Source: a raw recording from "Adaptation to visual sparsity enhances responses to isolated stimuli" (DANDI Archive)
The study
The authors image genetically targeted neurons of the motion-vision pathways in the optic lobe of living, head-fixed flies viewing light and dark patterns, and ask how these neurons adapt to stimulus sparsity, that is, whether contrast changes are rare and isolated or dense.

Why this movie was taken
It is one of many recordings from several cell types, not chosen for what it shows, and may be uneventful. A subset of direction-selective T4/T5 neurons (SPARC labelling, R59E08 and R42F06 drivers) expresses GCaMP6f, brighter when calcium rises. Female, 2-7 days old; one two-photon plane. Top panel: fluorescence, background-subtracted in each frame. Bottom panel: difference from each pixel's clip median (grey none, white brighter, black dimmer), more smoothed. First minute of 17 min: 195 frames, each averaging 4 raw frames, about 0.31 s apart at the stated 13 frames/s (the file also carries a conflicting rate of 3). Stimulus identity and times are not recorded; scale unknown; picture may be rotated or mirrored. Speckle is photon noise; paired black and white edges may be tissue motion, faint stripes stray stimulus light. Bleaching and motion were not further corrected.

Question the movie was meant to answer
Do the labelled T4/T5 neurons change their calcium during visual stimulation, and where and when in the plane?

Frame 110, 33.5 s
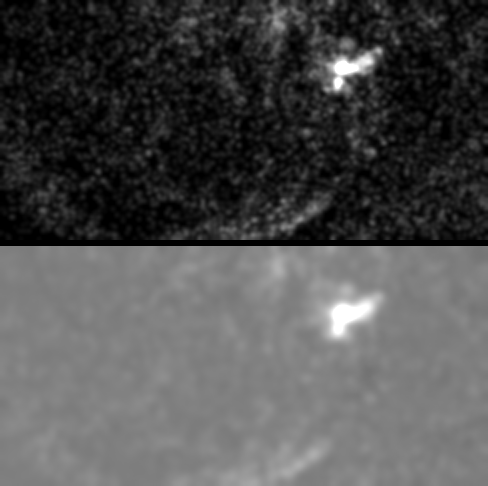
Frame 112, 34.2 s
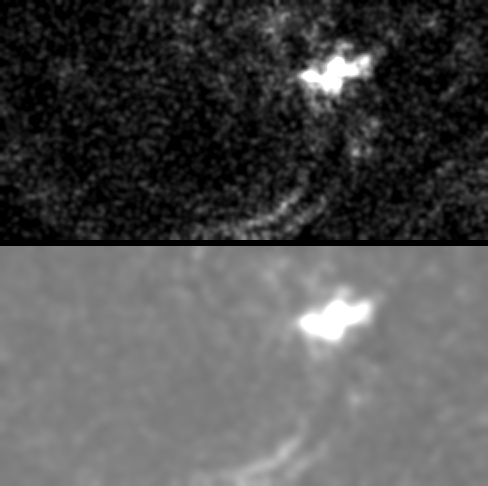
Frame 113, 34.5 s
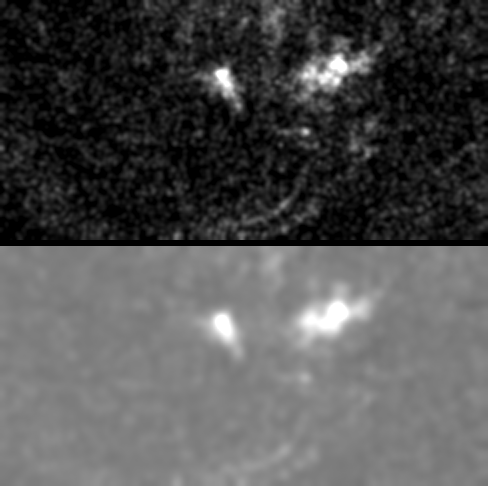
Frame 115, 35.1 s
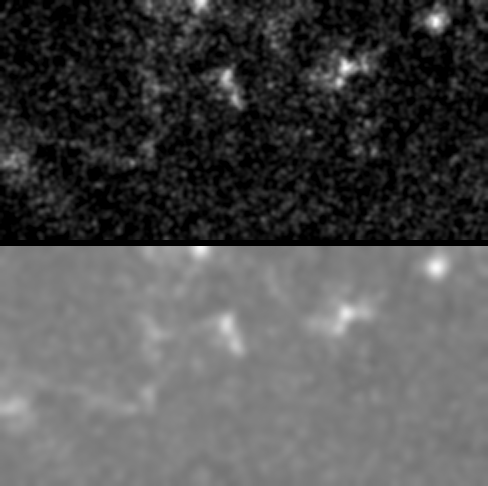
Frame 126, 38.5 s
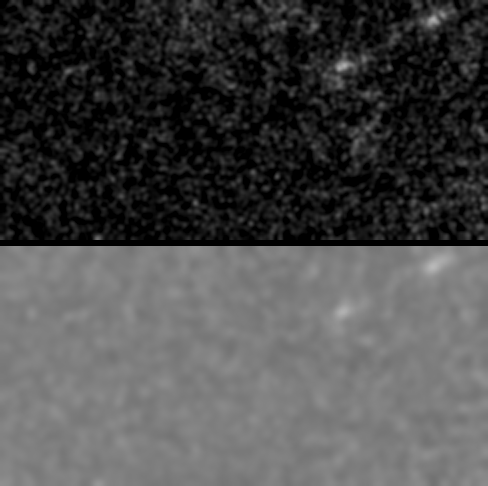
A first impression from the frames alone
Responses may form a travelling sequence across the plane at a roughly constant rate. Seen: in the 33-36 s bout the branched arbor is bright at 33.5 s, the separate process farther across at 34.5 s, the next hooked neurite at 34.8 s and the far strip at 35.7 s, in spatial order. At 45-46 s the edge arbor leads the loop in the same direction. In the 57-60 s bout the arbor again precedes the strip by about two seconds. Arbor to strip spans about half the plane width in 2.2 s, and edge arbor to loop about a fifth in 1 s, so the rates are similar. Known: T4/T5 neuropils are retinotopic. Inference: this could be one moving or stepping stimulus mapped onto the tissue. The notes treated these mainly as pairs and saw no simple sweep. Against it, the hook and patch at 8 s and the round spot at 35-38 s are out of order, and few sites were chosen after the fact.

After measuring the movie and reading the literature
Moving edges sweep retinotopically across T4/T5, both ways
Labelled motion-detecting nerve cells in the fly light up one after another across the picture, left to right in two episodes and right to left in two, at matching times in a second fly, as expected when a moving bar or edge crosses the eye and its map in the brain.

What could not be tested comes first: without a stimulus log nobody can compare these responses with stimulus position, and one minute of 17 was available. In this movie alone, only 1 of 4 sweep windows is significant by itself, and the 33-36 s bout on which the first reader built the case is the least orderly of the four (r = -0.51, p = 0.13).

T4 and T5 neurons each watch a small patch of the visual world, and their processes form a map. An edge crossing the eye should therefore light sparse processes one after another, and in reverse when it returns. Within 33-36 s the arbor, separate process, hooked neurite and far-left sites do peak from right to left, with one bright spot out of order. At 45-46 s the edge arbor leads the loop. These sightings are real.

The single-direction reading fails. Two of four sweeps run rightward: 11.4-14.2 s (r = 0.95) and 24.5-26.2 s (r = 0.79), the latter reversing the loop and edge-arbor order. The 57-60 s bout is also not a third copy: the process at x~226, the hook and the far-left sites stay near noise. Its resemblance is mixed in this movie (0.64 to 33-36 s, 0.58 to 8-11.4 s) but clear in the second fly (-0.03 and 0.77). I read the strip in the last frame as the start of another rightward sweep; the clip ends there.

The strongest evidence is that second fly, rec_16123668. With windows and directions carried over unchanged, 4 of 4 sweeps hold (r = +0.93, +0.96, -0.96, -0.96, each p < 0.001), across thresholds and without the alignment-filled frames. Activity in the two flies matches at zero delay (r = 0.70). A third T4/T5 fly holds in 1 of 3 windows. Both Mi1 movies show continuous diagonals in both directions; the Tm1 movie is uninformative. Quiet windows yield too few responsive columns for any sweep (0 of 14).

Frame averaging blurs timing by about 0.3 s but cannot order sites over 2-3 s, and image shifts are below one pixel. A moving edge or bar is thus the likely cause, about 90%, as inference; stepped flashes remain possible. Rates agree within about 1.6-fold. The sites counted are one plane per fly, so I claim nothing about T4/T5 in general.

It is ordinary. PMC8769539 already derives T4/T5 receptive fields from responses to crossing edges and states their retinotopy. The source paper's text was not found. A loose end, two arbors answering both directions, most simply reflects overlapping terminals.

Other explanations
(1) Chance order of chosen sites: about 2%. For: 3 of 4 main-movie windows are not significant alone. Against: 4 of 4 in the second fly with windows fixed beforehand; joint tests. (2) Internally generated wave: about 2%. Against: zero-lag match between two flies and pattern repeat near 48.6 s in both. (3) Processing or motion artefact: about 1%. Frame averaging, smoothing and median subtraction can blur times by about 0.3 s but cannot order sites over 2-3 s; a raster frame is under 0.1 s; image shifts are under 1 enlarged pixel; filled frames removed without effect. Excerpting to one minute does cut the 57-60 s bout. (4) Flashes or bars stepping along azimuth rather than smooth motion: about 5%; not excluded at 0.31 s, though Mi1 diagonals look continuous. (5) One leftward sequence in every bout: contradicted by two rightward sweeps.

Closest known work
Nearest opened: PMC8769539, GCaMP6f in T4/T5 axon terminals with ON and OFF edges crossing the screen at 20 deg/s, receptive-field centres derived from response traces with a 9.6 deg delay correction, anatomical position linked with visual space, T4/T5 stated to be retinotopic. Same: T4/T5 response time follows position as an edge crosses. Differs: not sparse labelling, stimulus known, no raw sweep shown in the passages read. Nothing of substance is left as new beyond seeing the sweep in sparse neurites. PMC5047565 (opened): T4/T5 terminal maps with gratings; no timing sequence in the passages read. PMC8371135 (opened): bar-mapped receptive fields of T5 inputs. PMC12488493 (abstract only): eye structure and T4/T5 direction maps.

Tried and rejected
Whole-minute autocorrelation: 24 s period, mean r only 0.27; full patterns match best at 48.6 s, but in the main movie 24.0 s is close behind (0.59 v 0.51). First regression, by merged sites with the first bout split at 11.75 s, gave r = -0.08 for 7.4-11.75 s and hid the strip as the start of the rightward sweep. Other windows: 47.4-50.6 s gives opposite slopes in the two flies (+0.84, p = 0.018; -0.84, p = 0.10); 55.8-59.7 s none (-0.66, p = 0.11; -0.06). rec_16123853, shifted 14.8 s: leftward 18-20 s holds (r = -0.83, p = 0.02), rightward weak (0.53, p = 0.17), 31-33 s none (0.13). Two windows were retuned in a check only; checks use the original ones. In the main movie leaving out the out-of-order spot was not done, as it would be selection after the fact. Speed in degrees and regression over 17 min could not be run.

